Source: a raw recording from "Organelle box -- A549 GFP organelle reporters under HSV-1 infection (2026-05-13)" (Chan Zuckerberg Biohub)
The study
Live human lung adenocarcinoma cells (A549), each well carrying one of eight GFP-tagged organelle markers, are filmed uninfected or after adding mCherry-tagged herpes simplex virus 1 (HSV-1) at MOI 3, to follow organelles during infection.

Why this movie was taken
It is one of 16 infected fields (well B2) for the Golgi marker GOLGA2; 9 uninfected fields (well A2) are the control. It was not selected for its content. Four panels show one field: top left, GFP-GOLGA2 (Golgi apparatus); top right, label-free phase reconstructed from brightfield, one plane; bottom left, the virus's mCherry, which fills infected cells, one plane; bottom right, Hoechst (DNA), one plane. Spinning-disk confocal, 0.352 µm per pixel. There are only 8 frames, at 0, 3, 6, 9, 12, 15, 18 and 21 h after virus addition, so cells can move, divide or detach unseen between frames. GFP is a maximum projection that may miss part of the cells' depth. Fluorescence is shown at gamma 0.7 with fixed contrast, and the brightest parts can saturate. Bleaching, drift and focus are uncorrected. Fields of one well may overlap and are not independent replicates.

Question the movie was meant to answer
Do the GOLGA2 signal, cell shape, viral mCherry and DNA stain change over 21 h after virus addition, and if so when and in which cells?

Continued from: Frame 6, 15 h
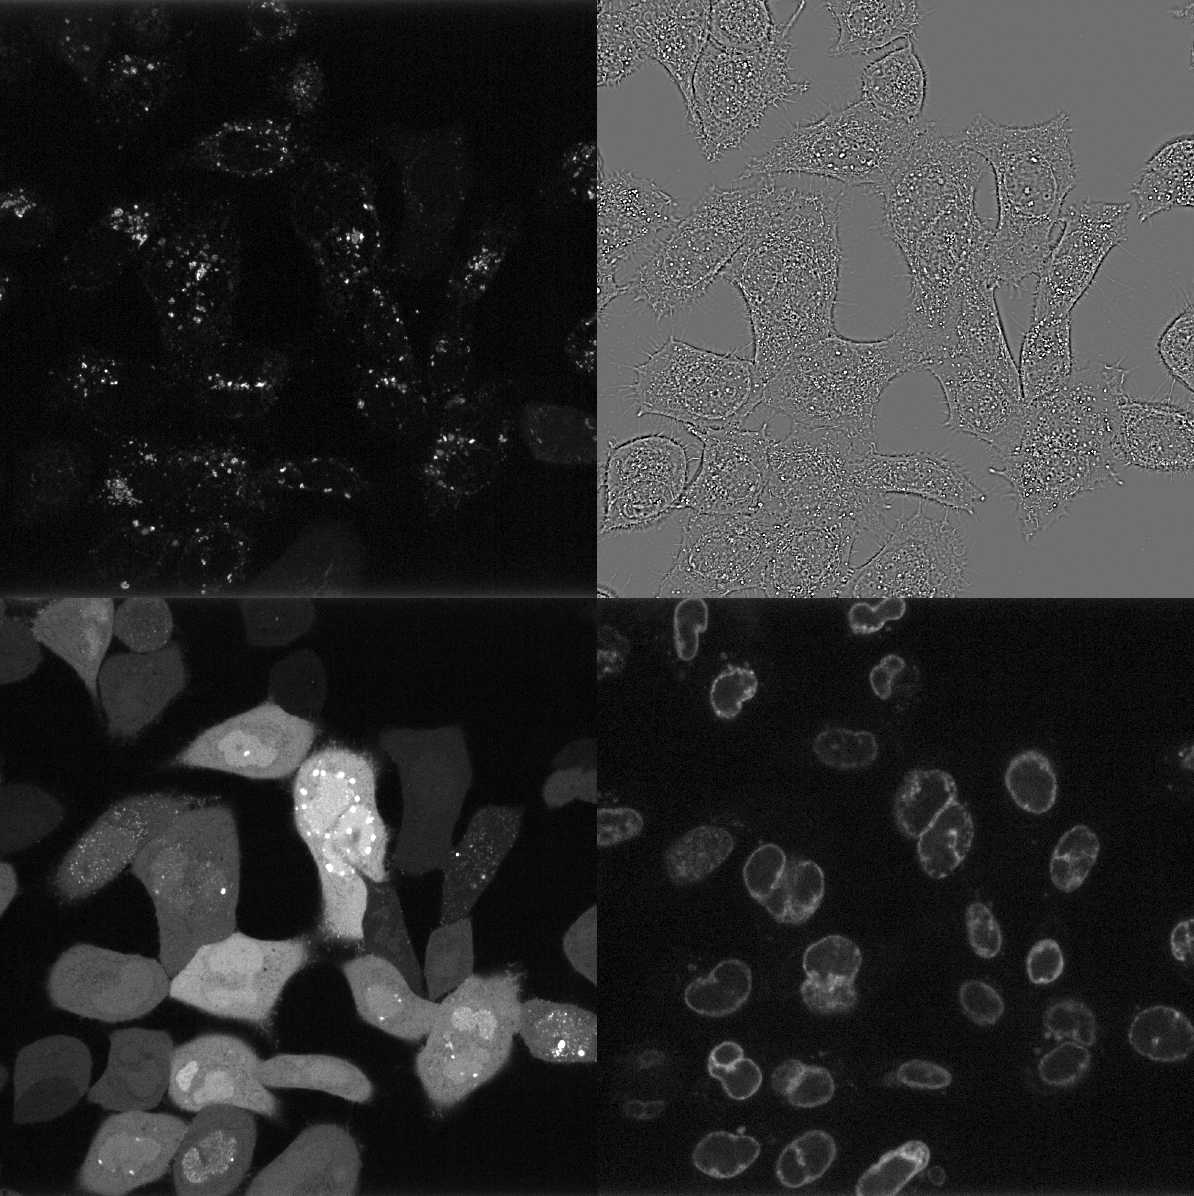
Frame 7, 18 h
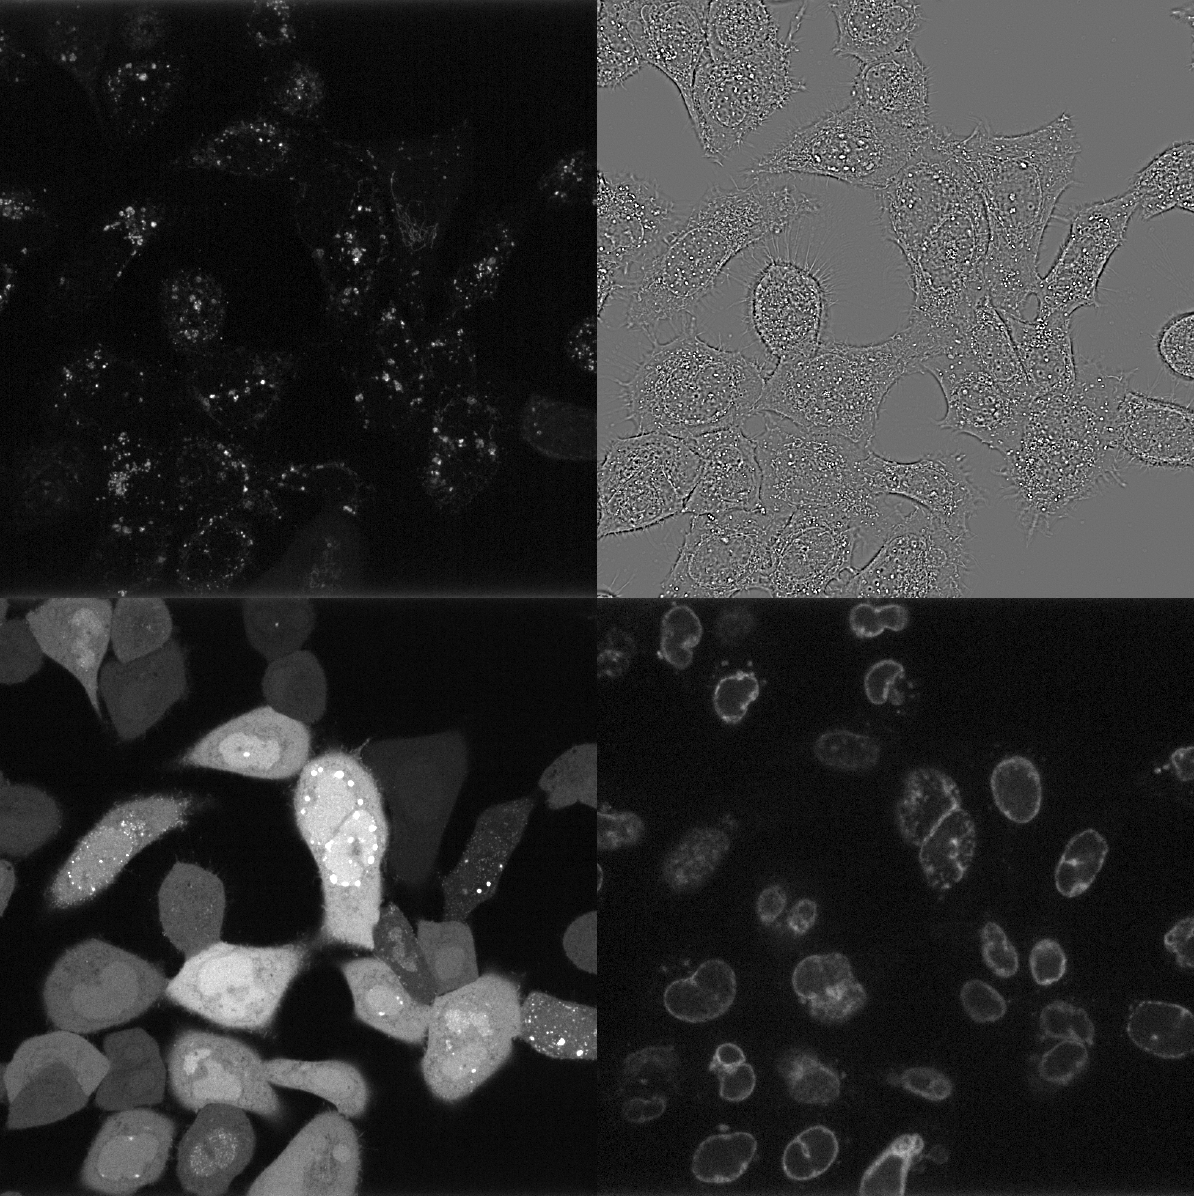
The infection keeps maturing without visible lysis, while one established infected cell abruptly contracts. This broad cell, which covered about 1,400 µm² at 9 h and was already mCherry-filled with nuclear foci, is now a rounded body of roughly 600 µm² anchored by long retraction fibres, so its actomyosin probably pulled in as adhesions weakened. Its GOLGA2 crowds into the smaller volume, and the two lobes of its nucleus, a single oval at 3 h, appear as smaller, separate profiles, partly because one plane cuts a taller cell. Contraction can therefore also strike well after viral expression begins. The rounded cell at the patch's margin has meanwhile flattened.

Two of the puncta-bearing cells gain larger, brighter foci, and the third, the dim neighbour of the bright pair, develops granular nuclear mCherry, probably new replication compartments.

GOLGA2 stays scattered in most cells, but the dim cell's fibrous network is visible again, so its absence at 15 h was not lasting Golgi loss.

The bright pair's cleft has smoothed out, and mCherry still fills its cytoplasm almost equally around both nuclei, as expected of one fused cell.

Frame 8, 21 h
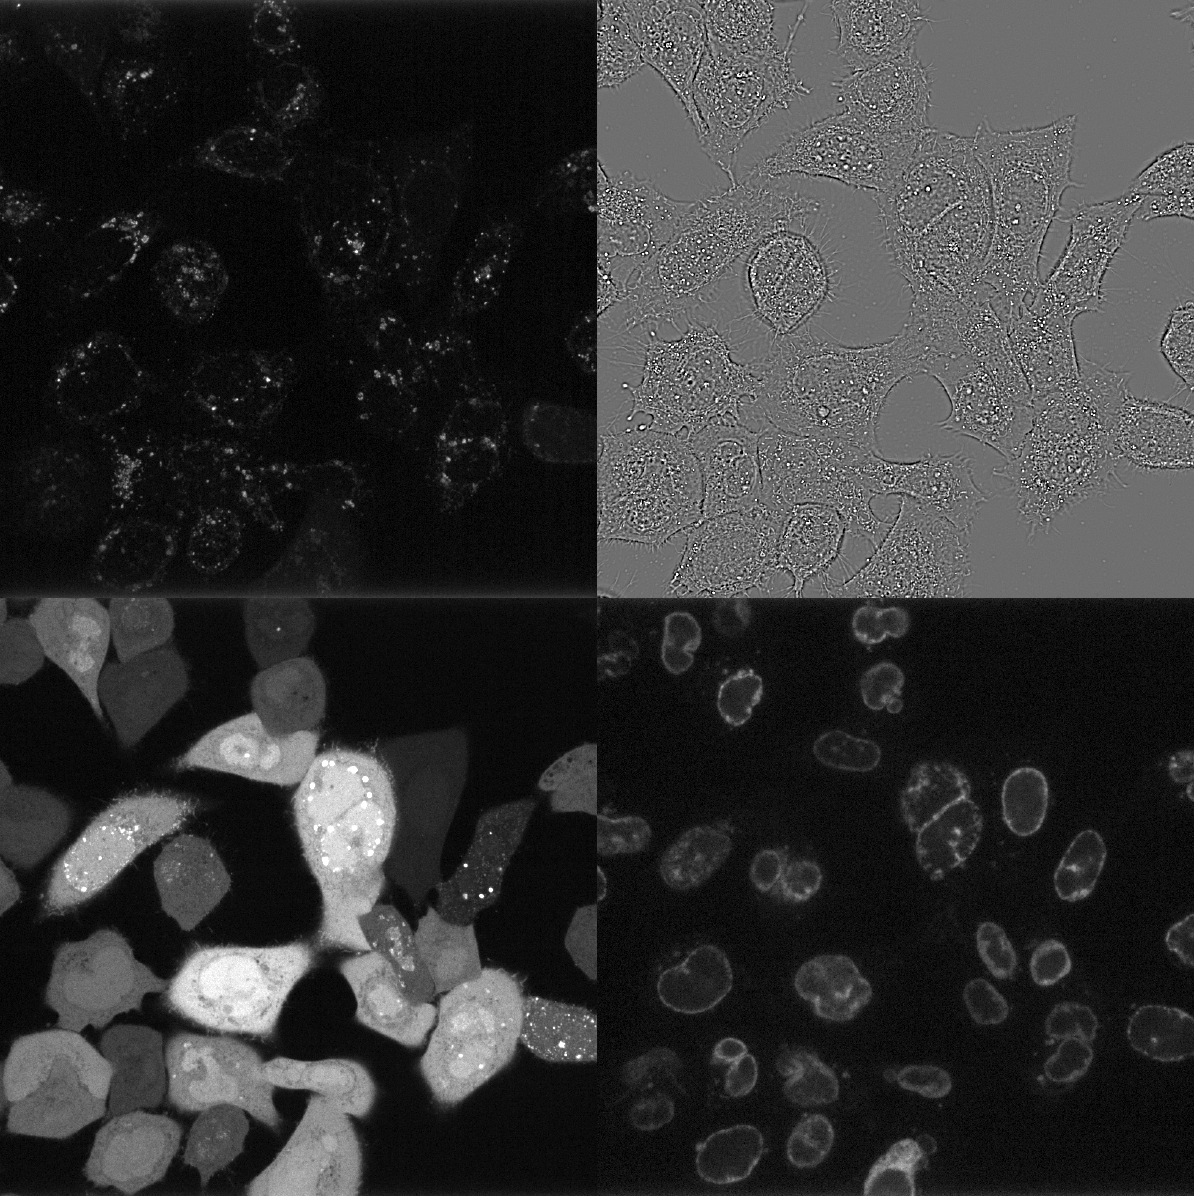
By 21 h the layer is deep in late infection, yet most cells stay attached and show no clear lysis. Nuclear viral mCherry keeps reorganising: it fills the brightest cell's nucleus almost evenly, the bright pair's neighbour gains coarser nuclear domains, and the elongated puncta-bearing cell brightens by about a third, with foci crowding its nucleus. Replication compartments are probably still enlarging and merging, as Hoechst stays at hollow nuclear rims.

Contraction continues cell by cell. A small infected cell near the patch's lower edge pulls in on retraction fibres, and a broad one develops a scalloped margin, probably as adhesions yield unevenly. The cell that contracted by 18 h widens slightly, and its two nuclear profiles enlarge and touch, but it has not respread.

GOLGA2 remains dispersed, often as finer, dimmer puncta. Bleaching contributes, since uninfected fields also dim over 21 h, but their displayed peak signal falls by about a fifth to a quarter and this field's by half, and their clusters stay compact. The dim cell's fibrous network fades again, so its visibility fluctuates.

The line across the bright pair follows its abutting nuclear rims, with mCherry nearly equal in the cytoplasm on both sides, so two nuclei in one shared cytoplasm remains the best reading.

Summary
HSV-1 redirects a host cell's nucleus, cytoskeleton and membranes toward making virus, and these A549 cells entered that programme at different times. At 0–3 h they formed flat patches, most with compact GOLGA2 clusters, textured nuclei and no detectable mCherry. By 6 h about 12 cells expressed mCherry, five of them barely, some nuclei were hollowing, and many cells, including some without detectable mCherry, had retracted. Several later respread.

Reporter-positive cells rose to about 17 at 9 h, 25 at 12 h and nearly all by 15 h. Nuclear mCherry domains enlarged while Hoechst thinned to rims and strands, as expected if replication compartments displace host chromatin (PMC6832731). GOLGA2 broke from about 60 pieces at 6 h to 126 at 9 h and over 200 by 18 h; in other cells HSV-1 also fragments the Golgi (PMC7948757, PMC5572415). Two neighbours probably fused between 6 and 9 h, and one established infected cell contracted by 18 h. Most cells remained attached at 21 h without clear lysis, so infection remodelled them long before any visible destruction.

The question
The movie answers it well for timing. All four readouts change: mCherry from 6 h in a minority and nearly all by 15 h; DNA from textured to hollow nuclei, from 6 h in some cells and widely at 12–21 h; cell shape by retraction at 6–9 h (cover 81% to 68% of the field), partial respreading to 75%, then individual contractions; GOLGA2 by dispersal, mainly from 9 h. The 0, 6, 9 and 21 h frames show this best.

Uninfected fields do none of this. In three of them cells filled their gaps (cover 65–71% to 90–97%), mitotic figures appeared, GOLGA2 clusters stayed compact and hollow nuclei were rare. Two other infected fields of the same well, where retraction was clearest by 9 h, repeat the changes. So infection, not culture or imaging alone, is the likely cause, although each condition is a single well. Bleaching explains part of the GOLGA2 dimming. Some mCherry-negative cells dispersed GOLGA2 or retracted, and a few cells lack a compact Golgi even uninfected, so the link is not exact cell by cell.

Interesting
1. Retraction at 6 h exceeded detectable reporter expression and often reversed. Because uninfected fields kept spreading, early viral effects on actin and adhesions are more likely than shared handling stress; alphaherpesvirus US3 can dismantle stress fibres (PMC5850386). The event is clear, its mechanism untested. Compare UV-inactivated and US3-null virus, imaging every 10 minutes with an adhesion marker.

2. Four cells showed mCherry puncta before clear diffuse signal, one at 9 h and three at 12 h; in two, puncta lay along the nuclear rim. They could be incoming particles reaching the nuclear envelope, or early assemblies. I'm fairly sure of the order, unsure of identity. Identify the tagged protein, co-stain capsids and nuclear pores, and block viral DNA synthesis.

3. Two cells, only one mCherry-positive at 6 h, shared one outline at 9 h and kept nearly equal cytoplasmic mCherry to 21 h, while foci came to ring both nuclei. Fusion is likely, though no frame catches the membranes joining. If so, an uninfected-looking cell can acquire viral protein from its neighbour. Mix cells with two cytoplasmic dyes and image every few minutes.

4. The cell with dispersed GOLGA2 at 0 h, probably the same one throughout, stayed dim in mCherry yet had a strikingly hollow nucleus by 12–21 h and a fibrous GOLGA2 network that came and went. Nuclear remodelling may uncouple from reporter level, and Golgi membranes may line up on microtubules. Confidence is low from one cell. Stain ICP8, tubulin and a second Golgi marker across many cells.

